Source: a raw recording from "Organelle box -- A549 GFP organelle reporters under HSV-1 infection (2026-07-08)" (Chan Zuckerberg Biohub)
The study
Live A549 human lung adenocarcinoma cells, each well carrying one GFP-tagged organelle marker, are left uninfected or infected with mCherry-tagged herpes simplex virus 1 (HSV-1) at MOI 3 and imaged by spinning-disk confocal.

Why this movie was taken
It is one of 32 infected fields (wells B1, C1) with the SEC61B marker, alongside 18 uninfected fields (A1, D1), in a systematic collection; it was not selected for an event and may be uneventful. This is well B1. Top left: GFP-SEC61B (endoplasmic reticulum), maximum projection that may miss part of the cell depth. Top right: label-free phase, one plane. Bottom left: viral mCherry, which fills infected cells, one plane. Bottom right: Hoechst (DNA), one plane. 0.351 µm per pixel. Seven frames, at 0, 3, 6, 9, 12, 15 and 18 h after virus addition; cells can move, divide or detach unseen between frames. Fluorescence is reduced in size, with gamma 0.7 and fixed contrast; the brightest parts can saturate. Bleaching, drift and focus are uncorrected. Fields of one well may overlap and are not independent replicates.

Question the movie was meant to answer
Do ER-marker distribution, cell shape, nuclear DNA stain and viral mCherry signal change over 18 h after virus addition, and if so when and in which cells?

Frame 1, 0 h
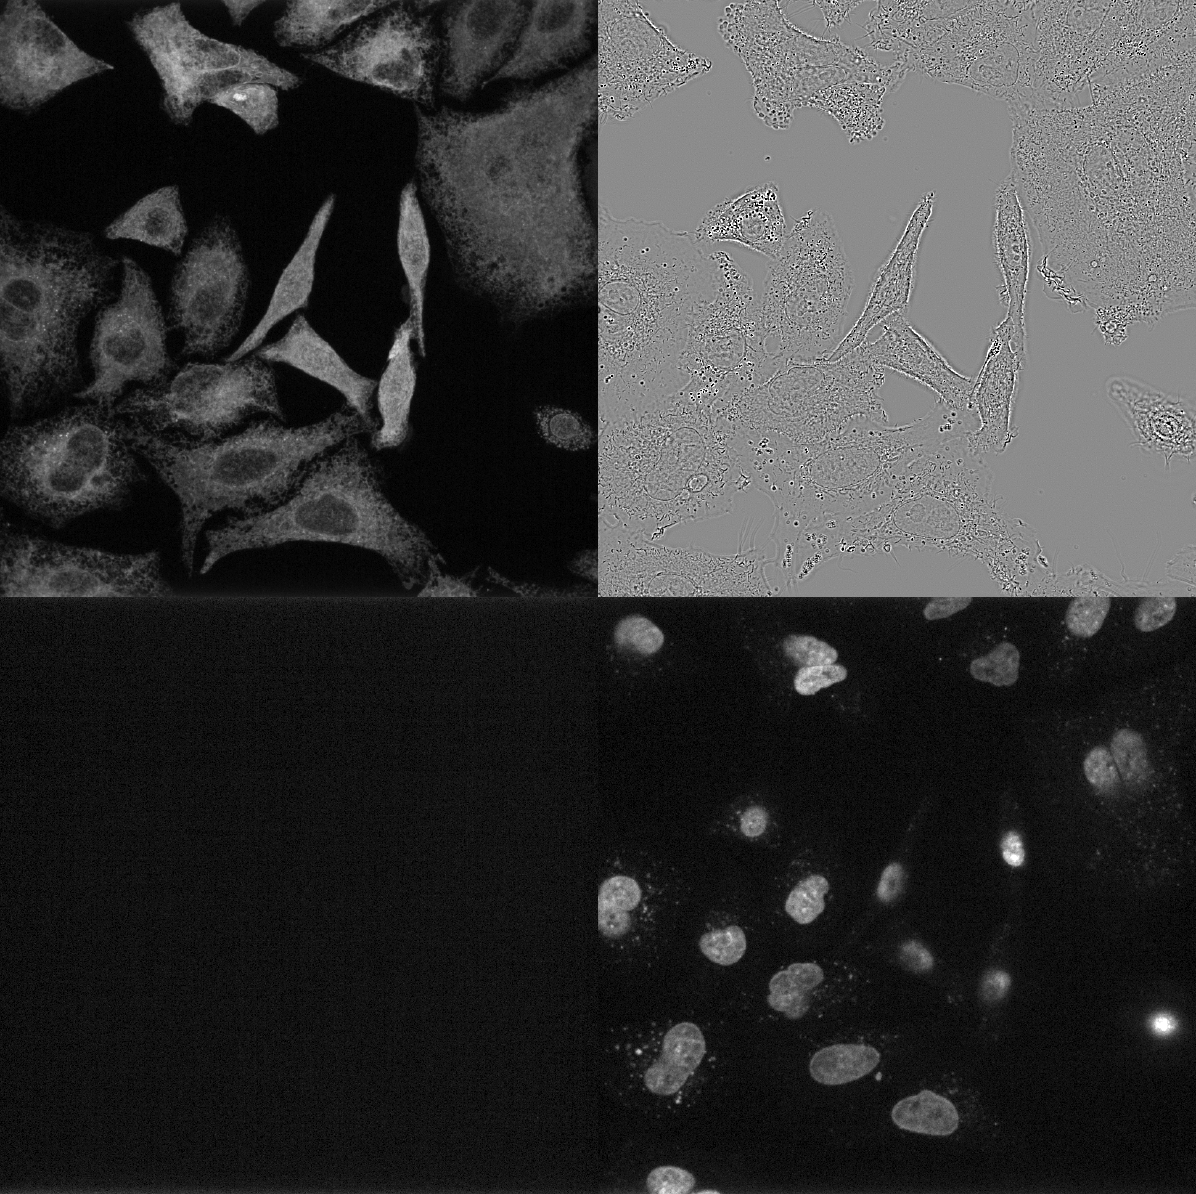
These A549 cells are at their pre-expression baseline. SEC61B is a tail-anchored subunit of the Sec61 channel, through which ribosomes thread new secretory and membrane proteins into the ER. Its GFP tag therefore outlines the ER, here a cytoplasmic network that thins to a lacy mesh at the edges of flat cells and is continuous with the nuclear envelope, seen as a rim around several nuclei. The narrow spindle cells look brighter, probably because their ER is stacked in a thicker body and summed by the projection.

HSV-1 is known to deliver its DNA to the nucleus, express genes in a cascade, replicate in nuclear compartments that displace host chromatin, and send capsids out through the nuclear envelope. Its glycoproteins are made at the ER, so the infection should tax both organelles being watched.

No cell shows viral mCherry yet, as expected before viral genes are expressed; this cannot tell us which cells virus has entered. Most cells are spread and attached, with textured interphase chromatin. The population is already uneven: several cells have paired or lobed nuclei, including one giant cell, and an isolated small cell has compact, intensely stained DNA, probably dying or stressed. That cell's condition cannot be blamed on infection.

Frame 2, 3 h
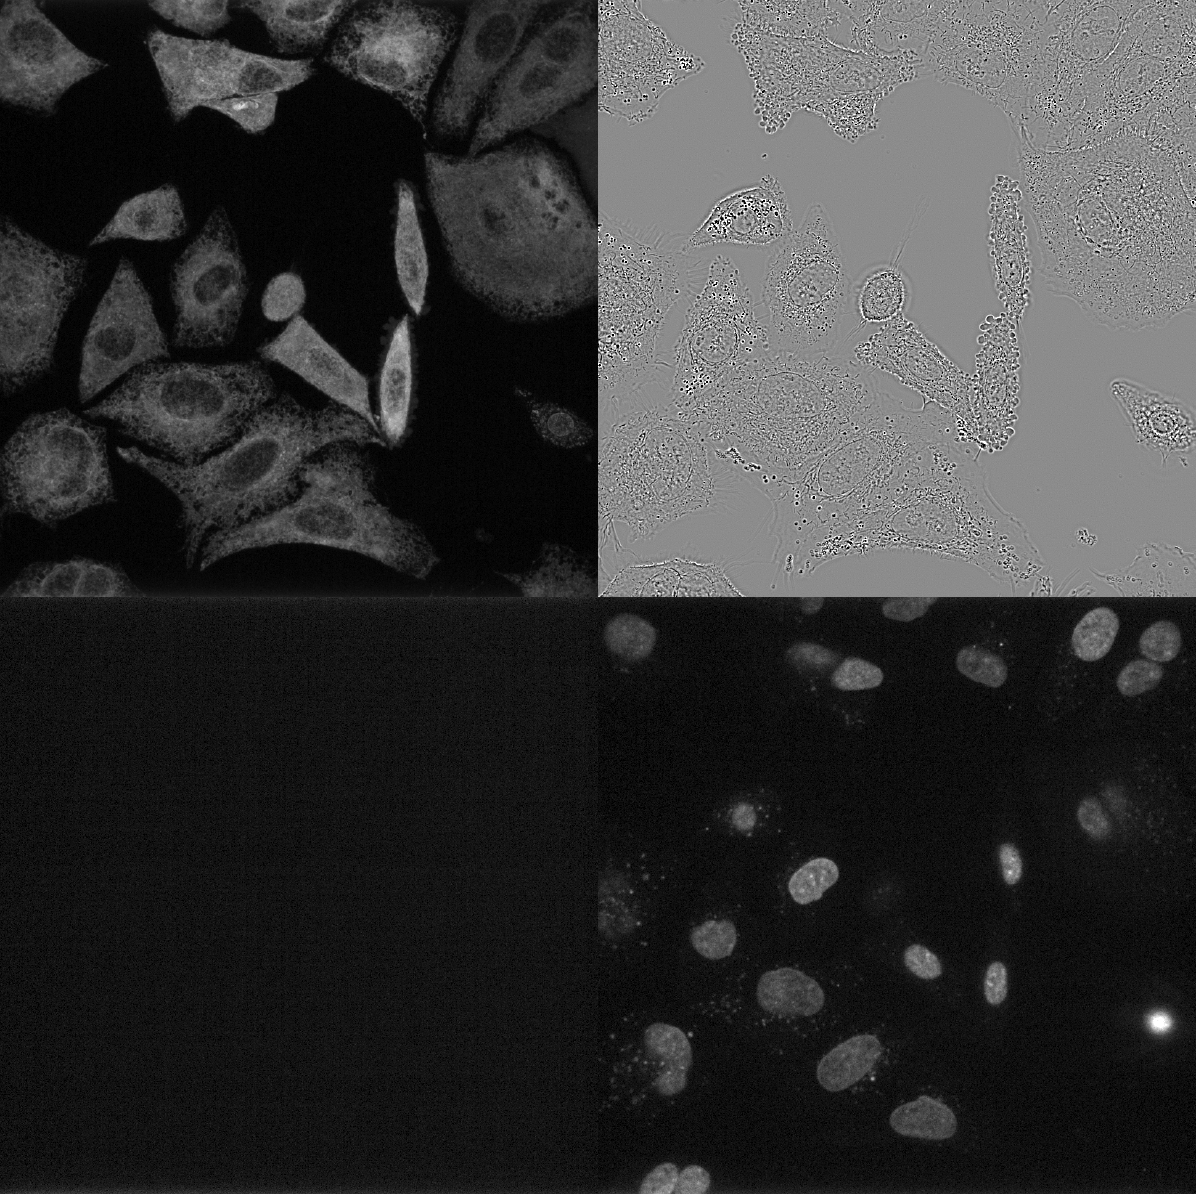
The cells are remodelling their shape and adhesion, but none yet shows viral mCherry, so no change can be assigned to infection. HSV-1 is known to begin its gene cascade within the first hours, so a dark reporter does not rule out entry.

One spindle cell has pulled in its long processes and rounded up, leaving thin retraction fibres still attached to the substrate. Its SEC61B gathers into a compact body. Its DNA is barely detectable, probably because rounding lifted the nucleus out of the Hoechst plane, so mitotic entry, stress and early detachment cannot be separated. The two neighbouring spindle cells now have scalloped, bleb-like margins.

The giant cell has a smoother outline and several holes in its ER, probably vacuoles or other organelles excluding it. Some lobed nuclei now look smoother and oval, consistent with nuclear reshaping, though rotation or focus could contribute. Most nuclei are dimmer, but bleaching is uncorrected.

The small cell with condensed DNA remains attached, so its suspected death is not progressing quickly.

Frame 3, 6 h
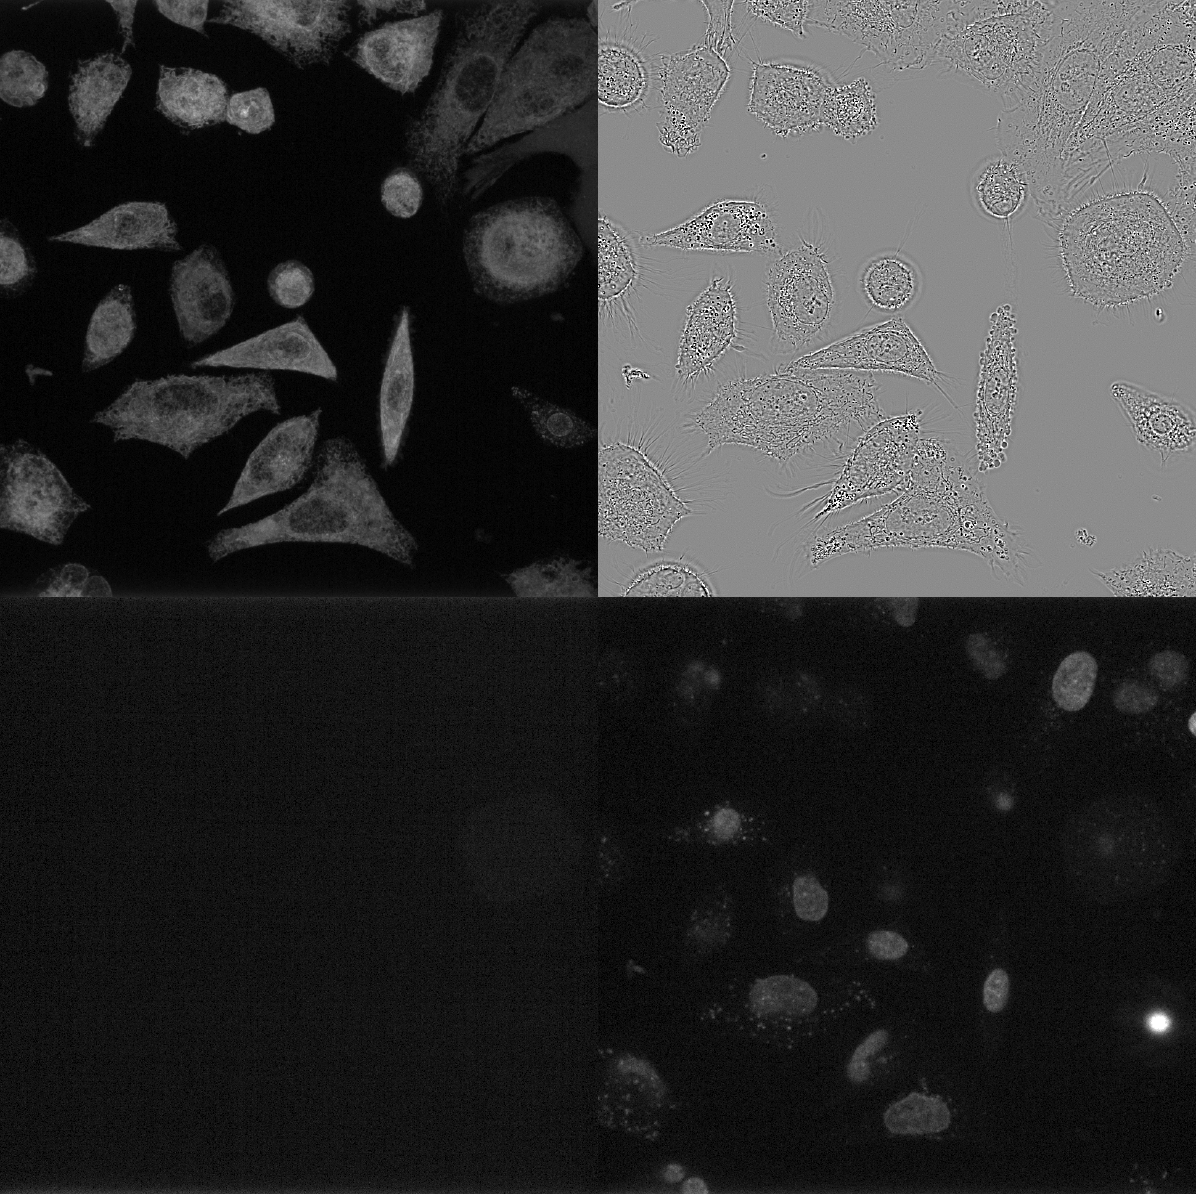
The cells are now losing spread area across the field: ER-labelled cells covered about half of it at 3 h and cover about a third now, while uninfected fields kept spreading over the same hours. The contraction is therefore probably part of the response to infection, although most of the cells show no viral product yet. The giant cell alone shows viral mCherry, a faint haze matching its outline and clearly above the surrounding background. This is probably early viral gene expression, though the cell has also thickened.

The giant cell has contracted from roughly 65 to 40 µm across, its ER concentrating around the centre and thinning at the rim. Other flat cells have pulled in, and several leave combs of retraction fibres, so their edges withdrew while adhesion sites held. Actomyosin contraction with weakening adhesion is the probable mechanism. HSV-1 is known to cause such rounding, but the dark cells cannot be shown individually to be infected.

Of the two blebbing spindle cells, one has probably rounded up and the other is still spindle-shaped and still blebbing, so there is no sign yet that blebbing reverses. The neighbour between them and the first rounded cell has become a smooth triangle. The earlier rounded cell is still round, making ordinary mitosis less likely. Many contracted cells show blurred or faint DNA, probably from nuclei lifting out of the plane rather than chromatin loss.

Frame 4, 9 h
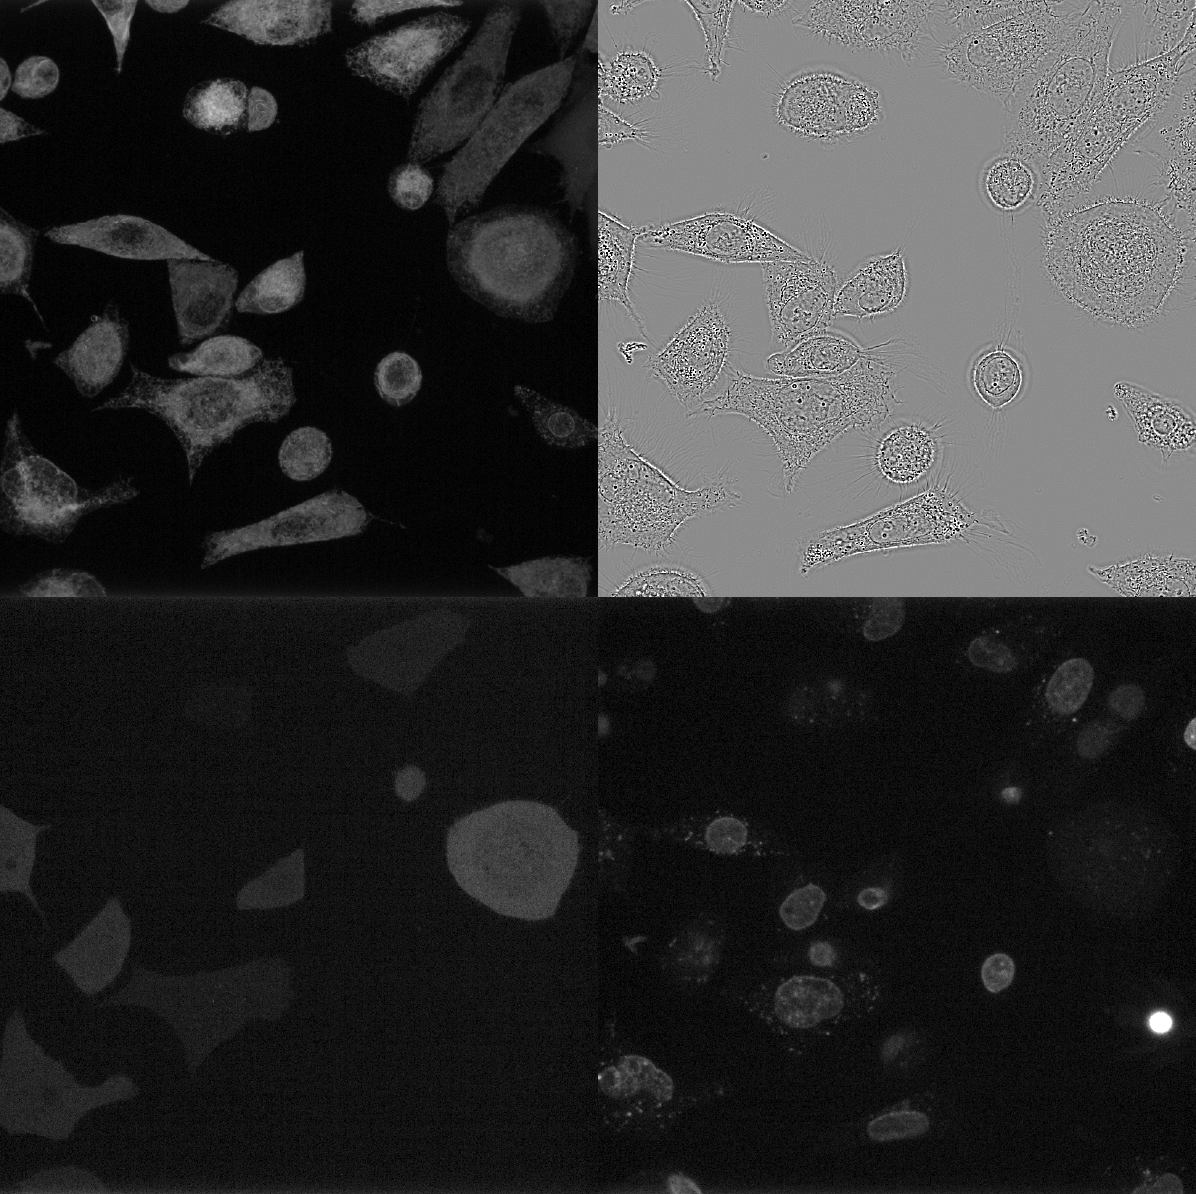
The infection has reached clear viral gene expression: mCherry fills the giant cell, about ten times its 6 h excess over background, and appears more weakly in several other cells. Onset and amount vary between cells, perhaps reflecting incoming genome dose, cell state or timing of entry.

Shape and mCherry do not match cell by cell. One rounded cell is positive, but two newly rounded cells, apparently former spindles, are dark, while several positive cells remain spread. Rounding could precede detectable reporter or arise independently. A teardrop-shaped positive cell may be a previously round cell that has re-spread, though the 3 h gap makes its identity uncertain.

The giant cell keeps dense central ER inside an ER-poor rim; a positive flat cell well away from it shows a sharper nuclear-envelope outline and bright ER strands beside the nucleus. Several nuclei, including some in mCherry-dark cells, show thin DNA-rich rims. In other cells HSV-1 replication compartments enlarge and push chromatin outward from about 6 to 11.5 h (PMC6832731), so early displacement is possible. But thin rims are also seen in uninfected nuclei, and most nuclei here are not yet brighter at the edge than inside, so this is not secure evidence of replication compartments.

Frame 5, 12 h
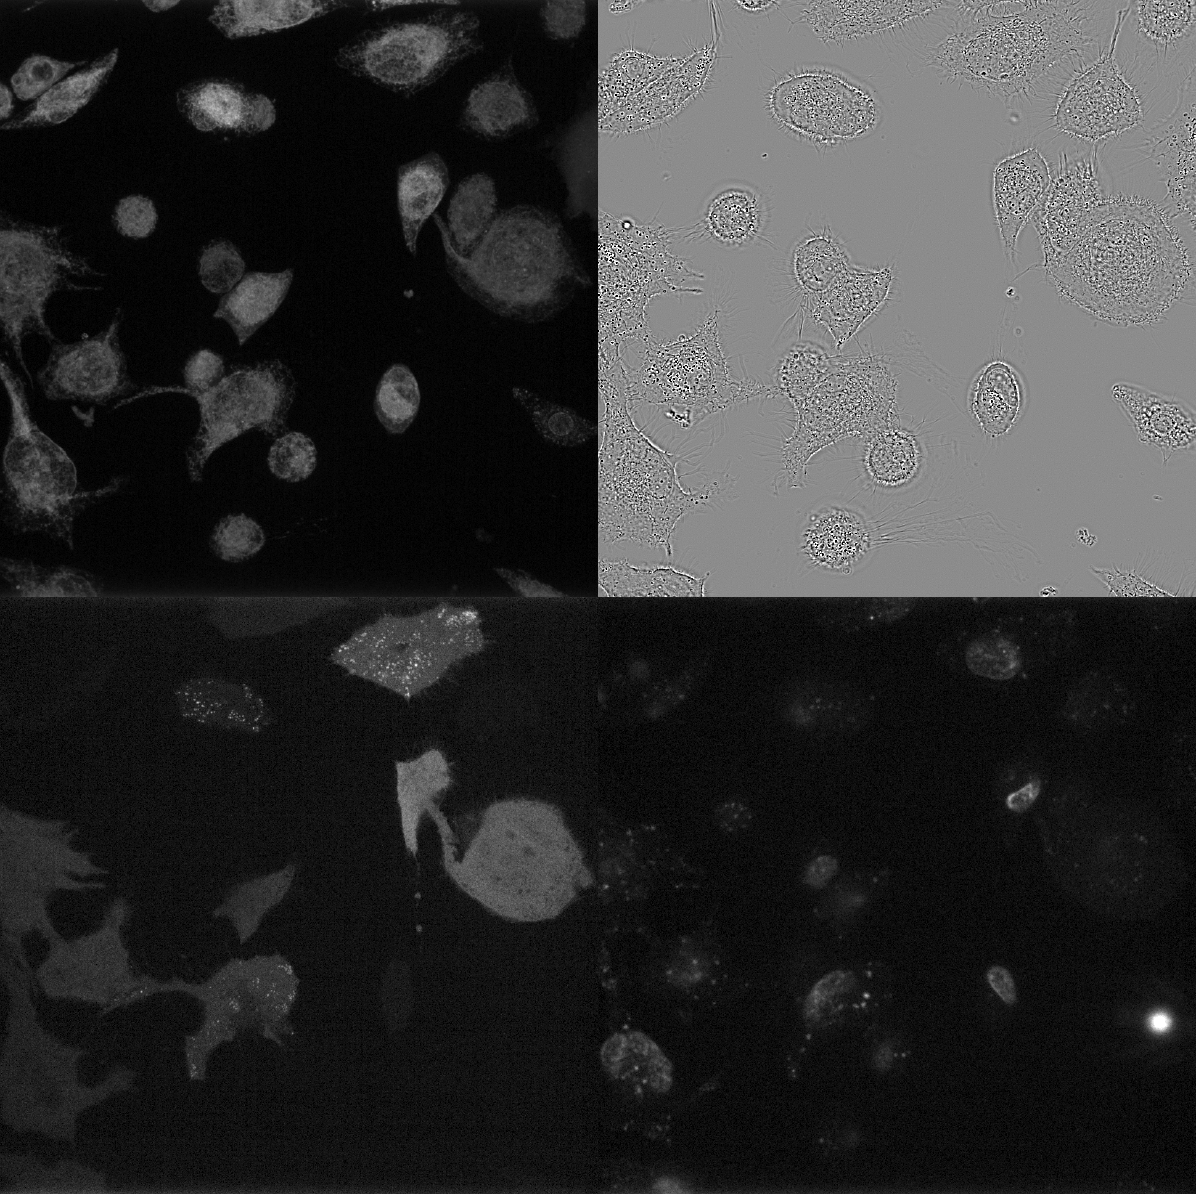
Viral expression is rising, but the cells still do not round up in step with it. The small round positive cell has probably re-spread into a teardrop, and its mCherry has risen most, overtaking the giant cell as the brightest in the field; so rounding need not end in detachment even in an infected cell. A flat, attached cell has brightened about fivefold, the giant cell only by half, and the isolated oval cell is now faintly positive. By contrast, several spindle or polygonal cells without clear mCherry have rounded, one leaving long retraction fibres. Uninfected fields do not contract like this, so these cells are probably infected below detection or responding to infected surroundings.

The teardrop's nucleus has a crescent-like, DNA-rich edge, consistent with viral compartments displacing chromatin, though nuclear tilt could contribute.

Three cells now carry bright mCherry puncta, one with little diffuse signal. These may be reporter accumulating in lysosomes or viral assemblies, but nothing here identifies them.

SEC61B follows cell shape, condensing in round cells and staying reticular in spread positive ones, with no obvious ER fragmentation. The dark cell pressed against the giant cell shows no sign of fusion.

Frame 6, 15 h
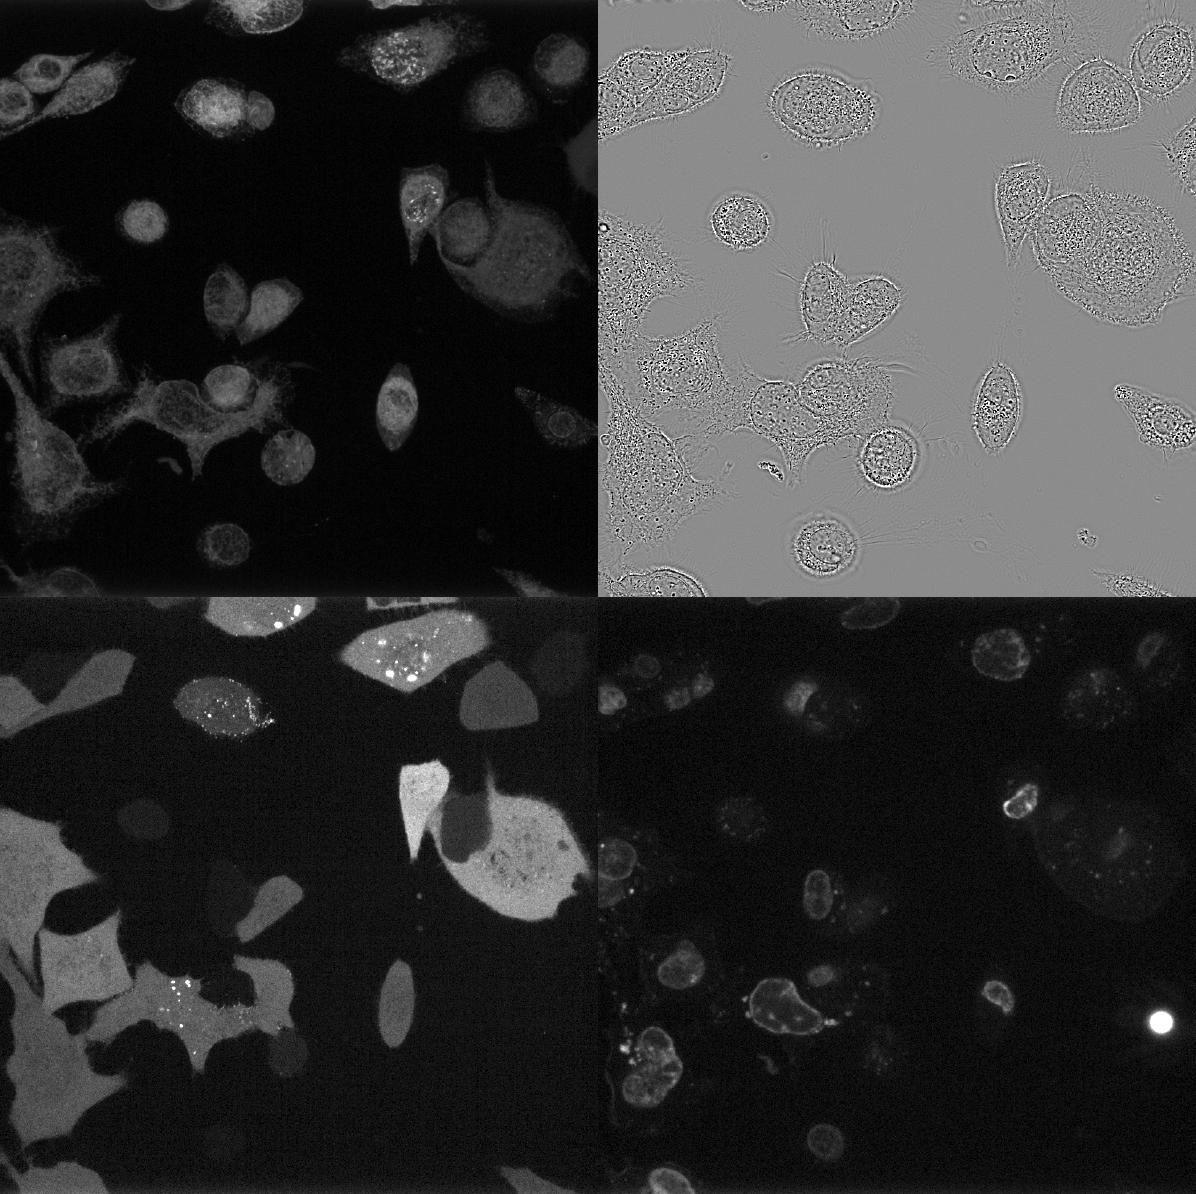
Viral gene expression has spread to nearly every cell and is still rising. Several cells that rounded while mCherry-dark are now faintly positive, so some were probably already infected at 12 h, and uninfected fields show no such widespread rounding. The isolated oval cell has lengthened as its mCherry strengthened, while a polygonal cell near the giant cell has lost its long process as mCherry became clear in it.

The ER now changes beyond cell shape: SEC61B forms bright patches over the nuclei of the teardrop cell and the punctate flat cell. Similar patches appear at this stage in other infected fields and were not seen in the uninfected fields examined, so they go with infection. HSV-1 is known to remodel nuclear and ER membranes, so membrane folding or proliferation is plausible; the projection cannot place the patches within the envelope. The teardrop lacks mCherry puncta, and in the flat cell the patches do not coincide with the puncta, arguing against simple bleed-through.

More nuclei show DNA-rich rims and darker interiors. Nearly half of those in focus are now brighter at the edge than inside, against about a tenth to a quarter in uninfected fields, strengthening the case for chromatin displaced by replication compartments, although sharper focus helps. In the flat cell, mCherry puncta have become fewer and larger, probably by merging. The dim cell indenting the giant cell keeps a sharp mCherry boundary, so their cytoplasms have not mixed.

